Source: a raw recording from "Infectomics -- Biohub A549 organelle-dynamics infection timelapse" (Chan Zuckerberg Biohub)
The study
Live human A549 lung adenocarcinoma cells carrying a fluorescent organelle reporter and, in most wells, a viral-infection sensor are filmed by light-sheet fluorescence and label-free microscopy. With this marker the record lists uninfected control and Dengue virus (MOI 5) fields.

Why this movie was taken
It is one of 12 uninfected control fields (wells B1 and B4; this is B4), with no virus or vehicle added, for comparison with infected wells. Fields of one well may overlap. Top panel: green = TOMM20 (mitochondria), magenta = mCherry viral sensor; overlap looks white. From general knowledge, not the record, such sensors sit in the endoplasmic reticulum and enter the nucleus once cut by the viral protease. Bottom panel: label-free phase, one plane, same field. 50 frames, 28 min apart, 4.5 to 27.37 h after the other wells were infected; 0.189 µm per pixel. Fluorescence is a projection that may not span the whole cell depth, shown with gamma 0.7 and fixed contrast; the brightest parts can saturate. Bleaching, drift and focus are uncorrected. Nobody chose this field for what it shows.

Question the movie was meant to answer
Without virus, how do the cells, their mitochondria and the sensor signal look and behave over about 23 h?

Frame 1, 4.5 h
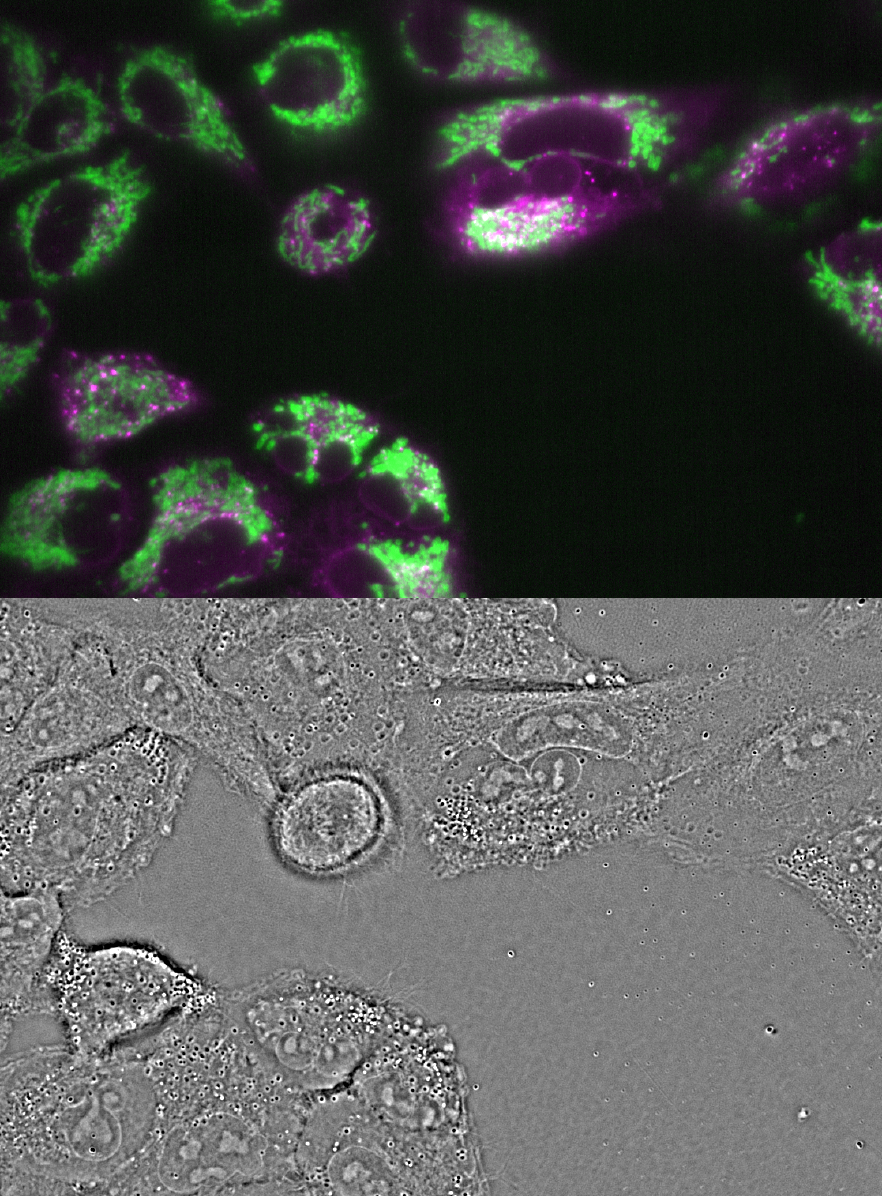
These are A549 cells, lung adenocarcinoma cells that grow as a flat, motile epithelial sheet. TOMM20, a receptor of the import complex in the mitochondrial outer membrane, outlines a network that microtubule motors position and fission and fusion remodel. The mCherry sensor probably sits on the ER and should release its reporter into the nucleus only when viral protease cuts it. With no virus here, the field tests what growth, division, migration and stress alone do to both signals.

The cells are subconfluent, attached and apparently healthy: they spread in islands around open substrate, with intact nuclei and prominent nucleoli in phase. Their mitochondria crowd around the nucleus, often to one side, as short rods and dense clumps that leave the thin margins nearly empty. The sensor varies strongly between cells. It faintly traces nuclear rims, as expected for ER continuous with the nuclear envelope, and no nucleus is brightly filled, so it appears uncut. Its bright puncta may be lysosomes or aggregated reporter. Some cells seem to have two nuclei or a lobed one, common in this aneuploid type of line.

One cell has rounded up, with fine retraction fibres and mitochondria ringing a clear centre; it is probably entering mitosis, though poor attachment could look similar.

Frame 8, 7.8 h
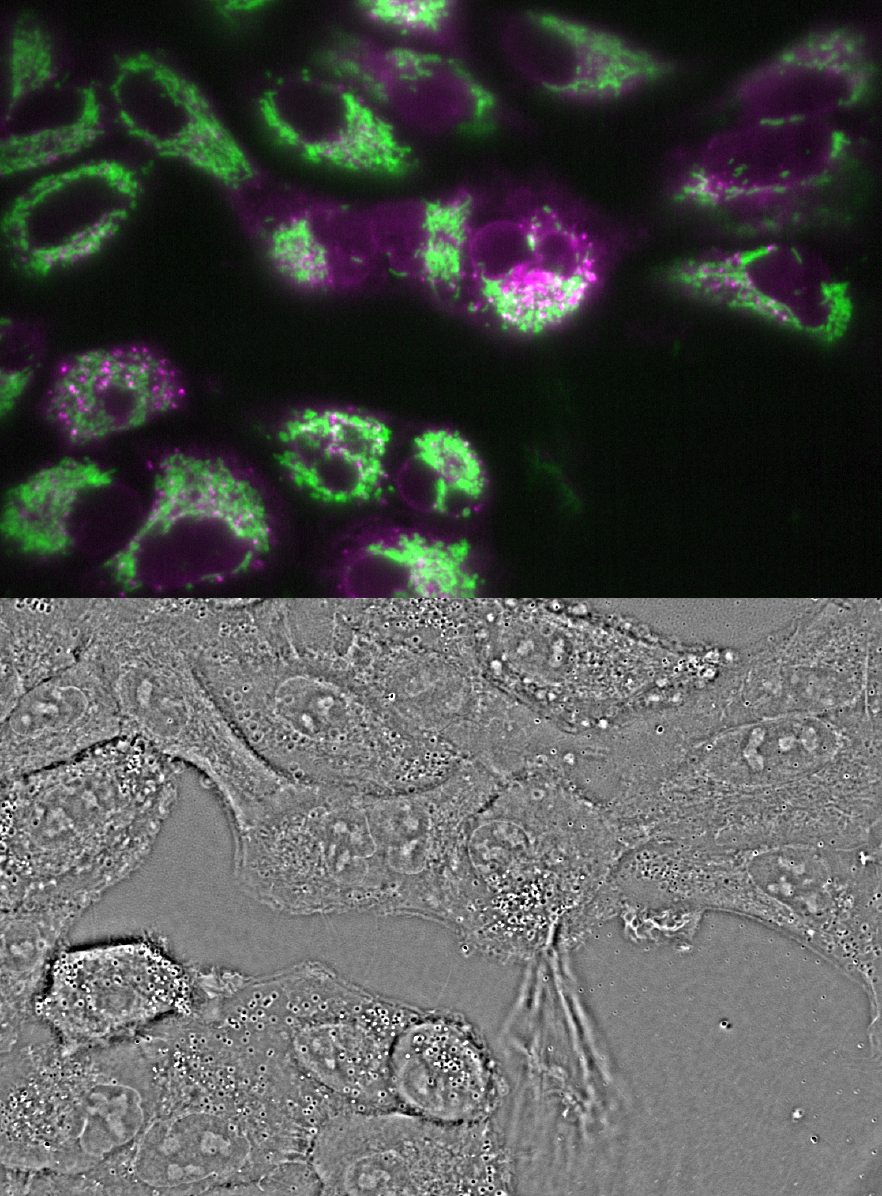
The rounded cell was in mitosis, which settles the earlier doubt about poor attachment. By 5.0 h it had split into two daughters with blebbing outer margins, as cortical contractility and pressure typically produce late in division. The blebs were gone by about 6.4 h and the daughters had flattened, probably as adhesions re-formed. Their nuclei sit side by side near the division plane, with each daughter's mitochondria clustered on its far side. Both inherited mitochondria and sensor.

The elongated cell above the binucleate one divided too. Its nucleoli, distinct at 4.5 h, had dissolved by 5.0 h; at 5.4 h it had contracted around a plate-like band, probably aligned chromosomes, in a centre free of mitochondria and sensor; by 5.9 h two cells lie there. The binucleate cell blebs along its margin at 5.4 to 5.9 h without dividing, so blebbing here is not confined to mitosis. In the lower island, a rounding cell still has a sensor-lined nuclear rim, so its envelope appears intact.

The binucleate cell shifted toward open substrate, then by 7.8 h a fan of fibres with faint TOMM20 signal appeared beyond its edge. A collapsed protrusion may have left them, though material from elsewhere could have snagged there. No nucleus fills brightly with sensor, even after division.

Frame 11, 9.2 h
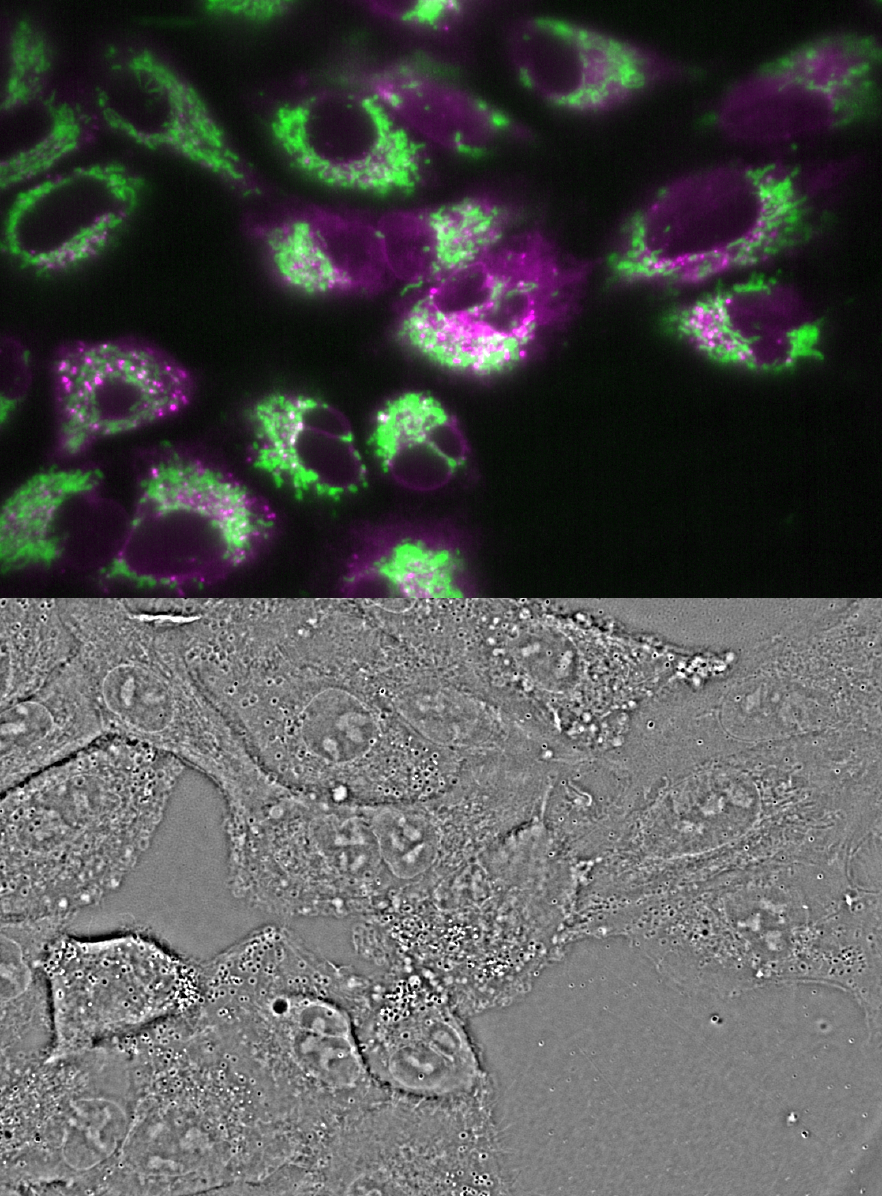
The bright binucleate cell is migrating into the gap between islands. It pushed out a mitochondria-filled taper by 8.2 h, then broadened, and by 9.2 h its granular front touches the lower island. Its paired nuclei trail behind most of the mitochondria and sensor puncta, with a few mitochondria between them. In many migrating cells microtubules bias organelles forward this way, though traction could contribute. The fibre fan vanished by 8.2 h, so loosely snagged material now seems at least as likely as anchored retraction fibres.

The right-hand elongated cell pulled in its tapered process by 8.2 h, drawing its mitochondria into compact clumps around the nucleus, probably after adhesions released.

The rounded lower-island cell flattens without dividing. Sensor-lined rims and a strand of mitochondria show a lobed or double nucleus, so its rounding did not lead to mitosis here. The first division's daughters stay adjacent, and one has gathered its mitochondrial band into a rounder cluster. No nucleus fills brightly with sensor, as expected without protease.

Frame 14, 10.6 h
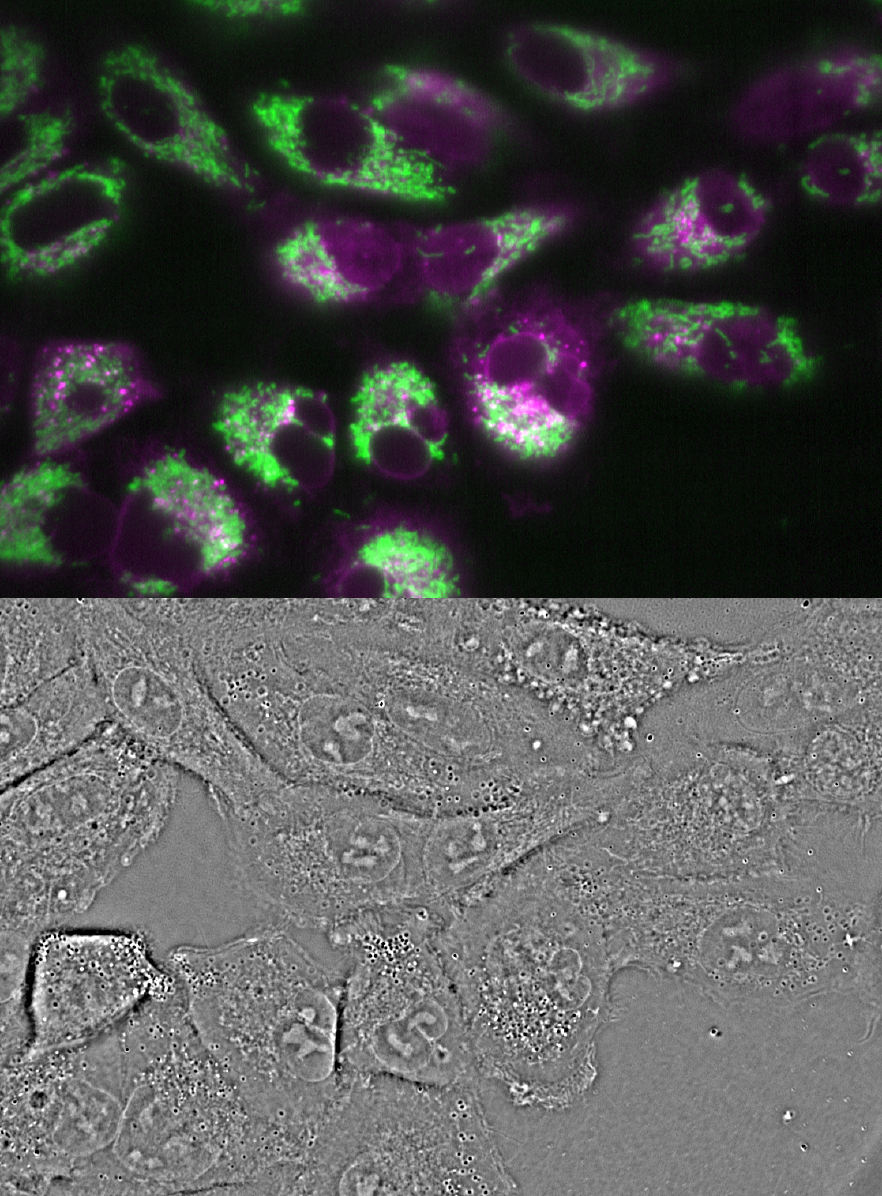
The large cell at the right divided within about an hour. Its long, intact nucleus was still visible at 9.6 h; by 10.1 h it had contracted, leaving retraction fibres, with mitochondria scattered as short rods around a sensor-poor centre, probably the spindle and chromosomes excluding ER. By 10.6 h two smaller cells with separate nuclei lie well apart, both carrying mitochondria and already flattening. Mitotic fission, known from other cells, could explain the separated rods. Diffuse sensor over the new nuclei remains dim; it could be overlying ER or reporter trapped as envelopes re-formed, and is not evidence of cleavage.

The binucleate cell did not push through the lower island. After contact it slid around the neighbour and spread on open substrate, as in contact inhibition of locomotion. Its mitochondria still lead the nuclei, and a faint sensor patch marks the ruffling front. The adjacent cell above stretched its mitochondria into a taper as this neighbour left.

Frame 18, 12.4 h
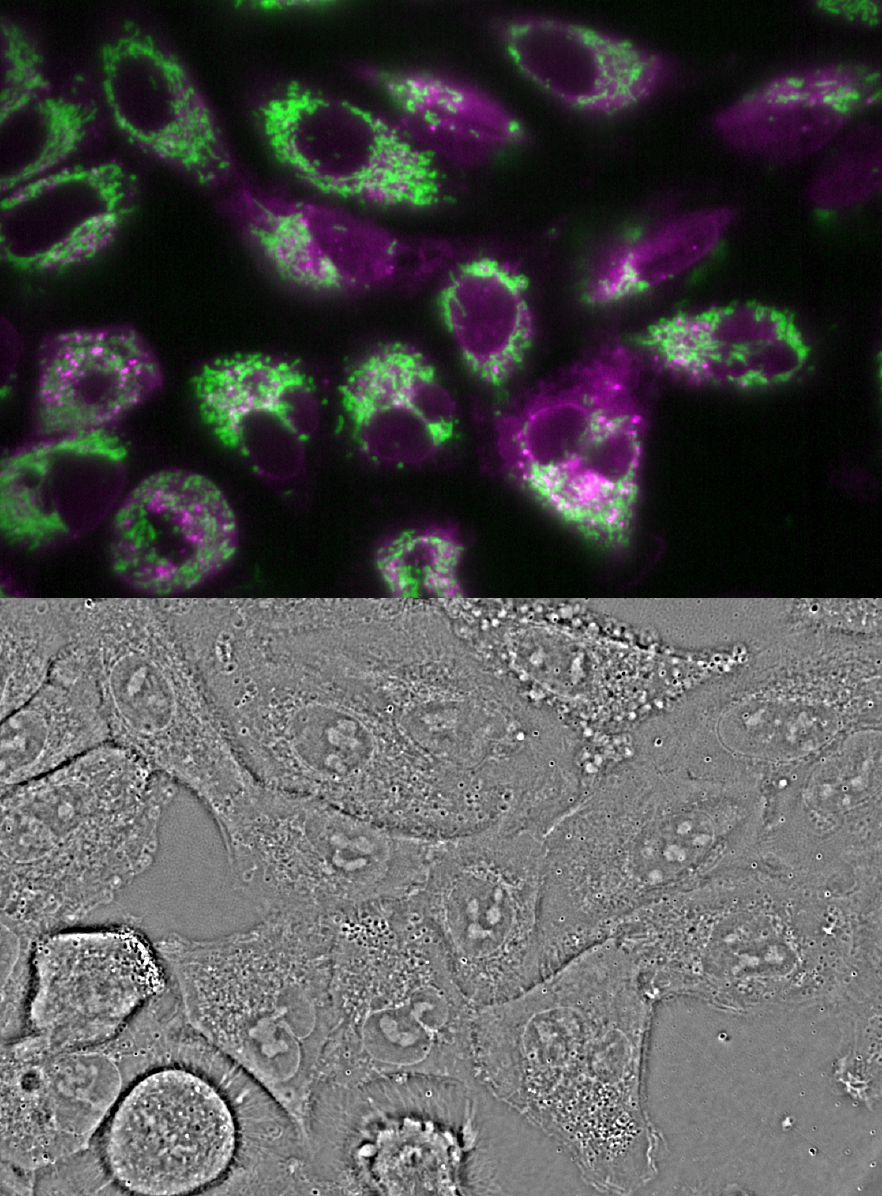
Mitosis now appears in the lower island. One cell that was flat with a visible nucleus at 12.0 h is a sphere tethered by retraction fibres at 12.4 h. Rounding at this speed fits cortical contraction and loss of focal adhesions at mitotic entry. Its mitochondria and sensor puncta have left their one-sided cluster and lie scattered around an irregular clear centre, probably chromosomes and spindle. A neighbour at the field edge also contracted, with blebs and fibres; division is likely, but detachment is possible.

The right-hand daughters keep spreading, and the one nearer the centre now shows several distinct nucleoli, consistent with nucleolar reassembly in early G1.

The pair above the binucleate cell is separating: one moves into the space behind that migrant, and its mitochondrial taper redistributes into a ring of rods around the nucleus, suggesting its polarity is resetting. The binucleate cell's ruffles subside, but mitochondria still lead its nuclei and diffuse sensor, probably ER, fills its rear. No nucleus fills brightly with sensor.

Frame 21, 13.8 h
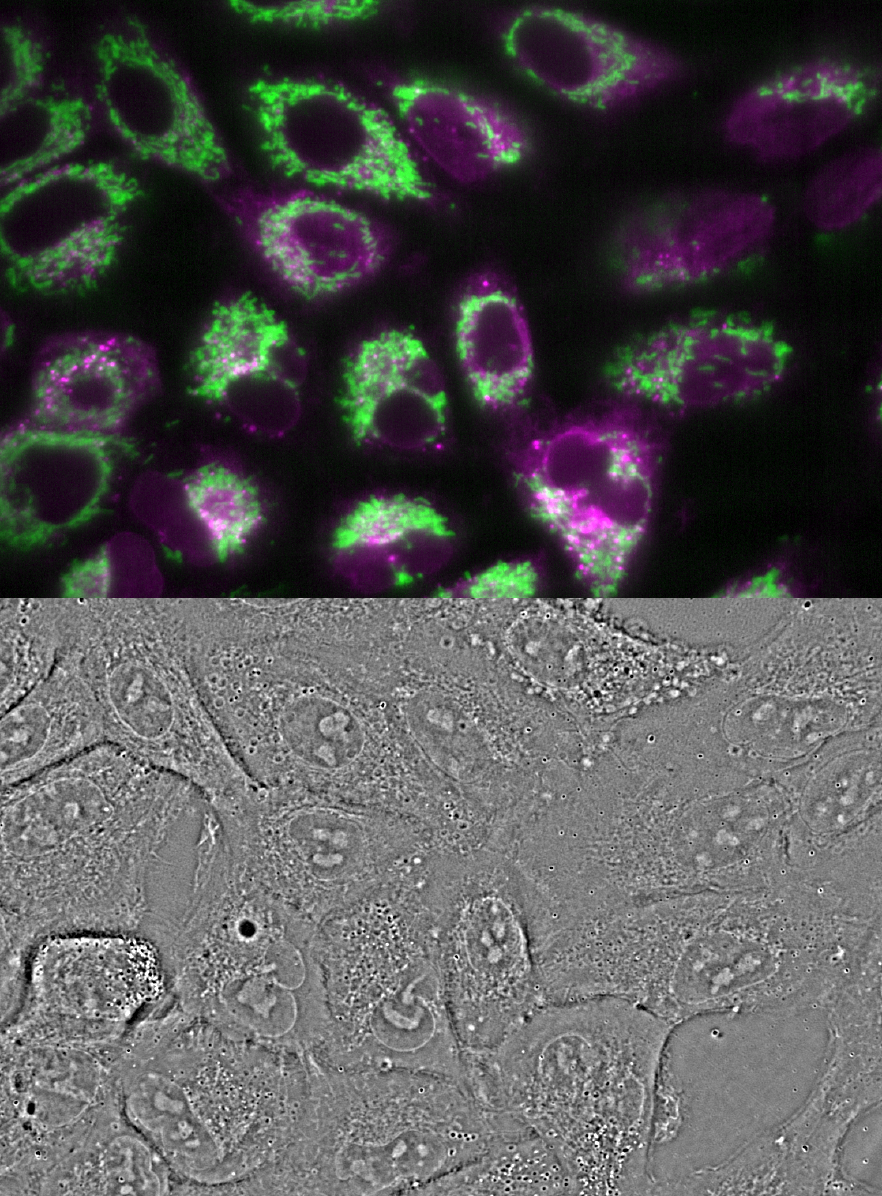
The rounded lower-island cell completed mitosis within about half an hour: by 12.9 h two flattening cells replaced the sphere, and by 13.4 h both had nuclei on their facing sides, with mitochondria and sensor puncta packed on the far sides, perhaps following the centrosome and microtubules. Both daughters re-form misshapen nuclei. By 13.4 h the smaller one has a nucleus with a side lobe, and by 13.8 h the larger has two unequal lobes or nuclei. Chromosomes were probably enclosed in separate groups as envelopes re-formed, so the lobed nuclei common here can arise even when the cell body divides completely. The blebbing edge cell respread instead of detaching, and a second cell appears beside it at the field border, so it was probably finishing division; it too has a lobed or double nucleus.

Diffuse sensor fills the new nuclei more than many interphase ones. With no virus, this probably reflects reporter trapped as envelopes re-formed, or overlying ER, so modest nuclear signal alone cannot indicate protease.

The cell behind the binucleate migrant sheds its polarity: its nucleus moves toward the mitochondrial cluster, which spreads into a ring. Flattening daughters and advancing neighbours are closing the open substrate.

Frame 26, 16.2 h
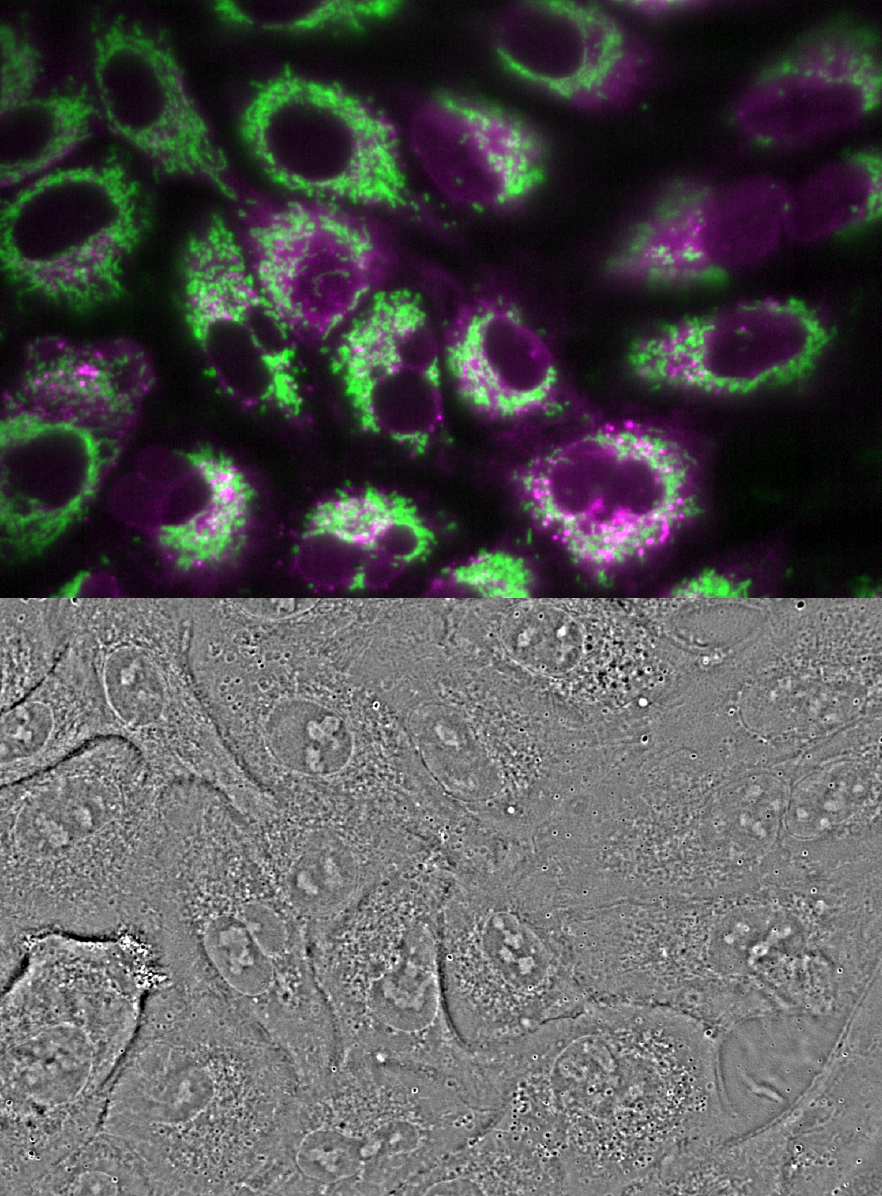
The sheet now changes mainly by spreading: no cell rounds for division, and neighbours flatten into the bare gap near the centre-left and shrink the one beside the binucleate cell. That migrant loses its polarity early. By 14.3 h its mitochondria begin to surround the paired nuclei, and by 16.2 h they and the sensor puncta form a nearly complete ring. Crowding probably ended its directed migration and let microtubules redistribute organelles, though lost front traction could contribute. The trailing neighbour did not keep an even ring: its mitochondria form a crescent by 14.8 h and only partly re-encircle the nucleus.

In two central cells with large and small nuclear lobes or separate nuclei, mitochondria extend past the nucleus, with a thin strand between the parts in one.

The two right-hand nuclei that come together by about 15 h are the sisters of the 10.6 h division, which had moved apart. Their mitochondria again lie on the outer sides, so the daughter layout can be present some five hours after division, either retained or restored as the sisters met. Diffuse sensor fills both nuclei dimly; no nucleus fills brightly, consistent with uncut reporter.

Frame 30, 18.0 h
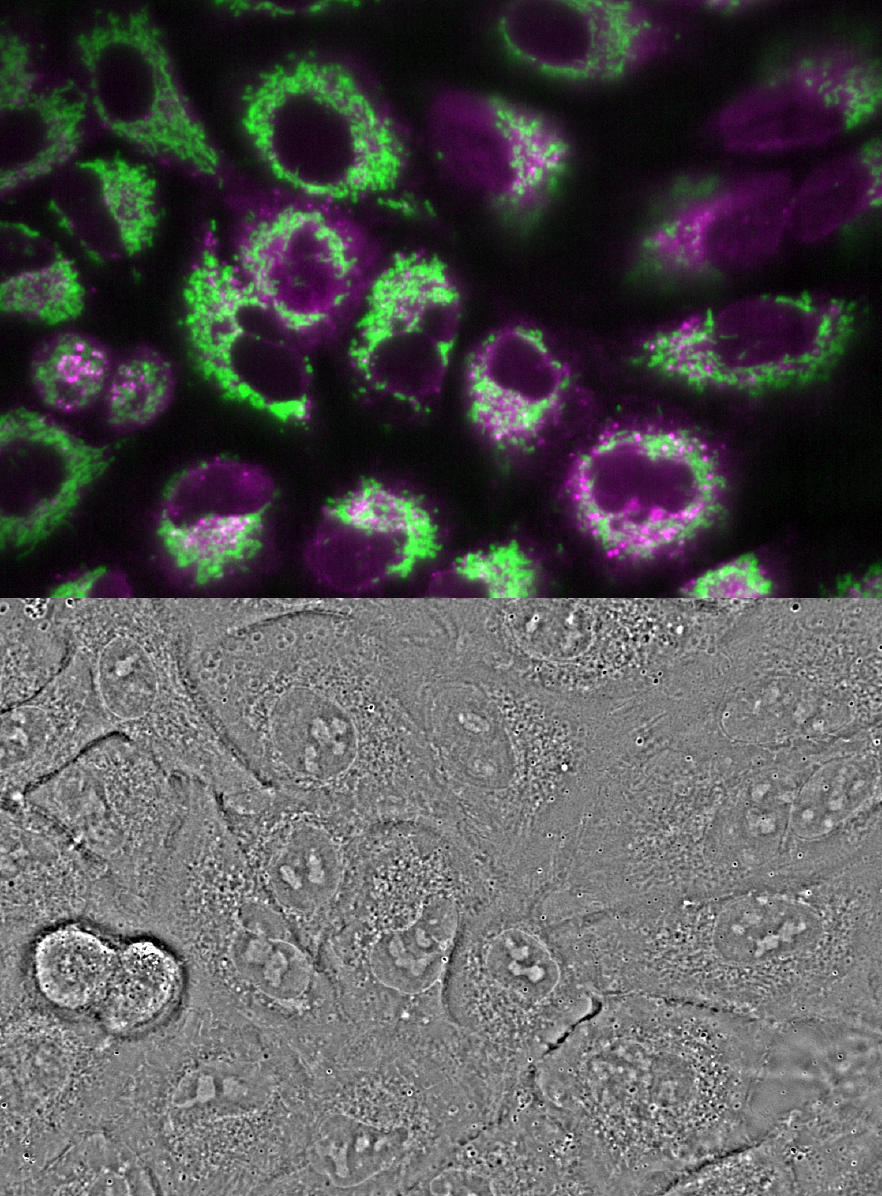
Two cells at the left divide, out of step with each other, and a third probably divides at the lower border. The mitochondrial ring of the upper left cell is gone at 16.6 h, when the rounded cell holds rods scattered throughout. By 17.1 h it has split, and by 18.0 h both daughters are flat. Their nuclei face each other and mitochondria gather on the far sides, repeating the earlier pattern. The sensor-rich cell below keeps its long-standing domed, angular shape until 16.6 h, is a sphere at 17.1 h, and has pinched into two rounded halves by 17.6 h. These stay round at 18.0 h, so respreading is slower here. One half seems to carry more sensor puncta, perhaps by chance partitioning. Below the binucleate cell, an elongated neighbour withdraws by 17.1 h, leaving a retraction fibre that carries sensor and mitochondria, domes up at 17.6 h, and gives way to two mitochondrial masses by 18.0 h.

Interphase cells also reposition organelles: one central ring collapses into a crescent, and a lower cell's crescent swings partway around its nucleus, probably following the centrosome and microtubules. The binucleate cell keeps its ring. No nucleus fills brightly with sensor.

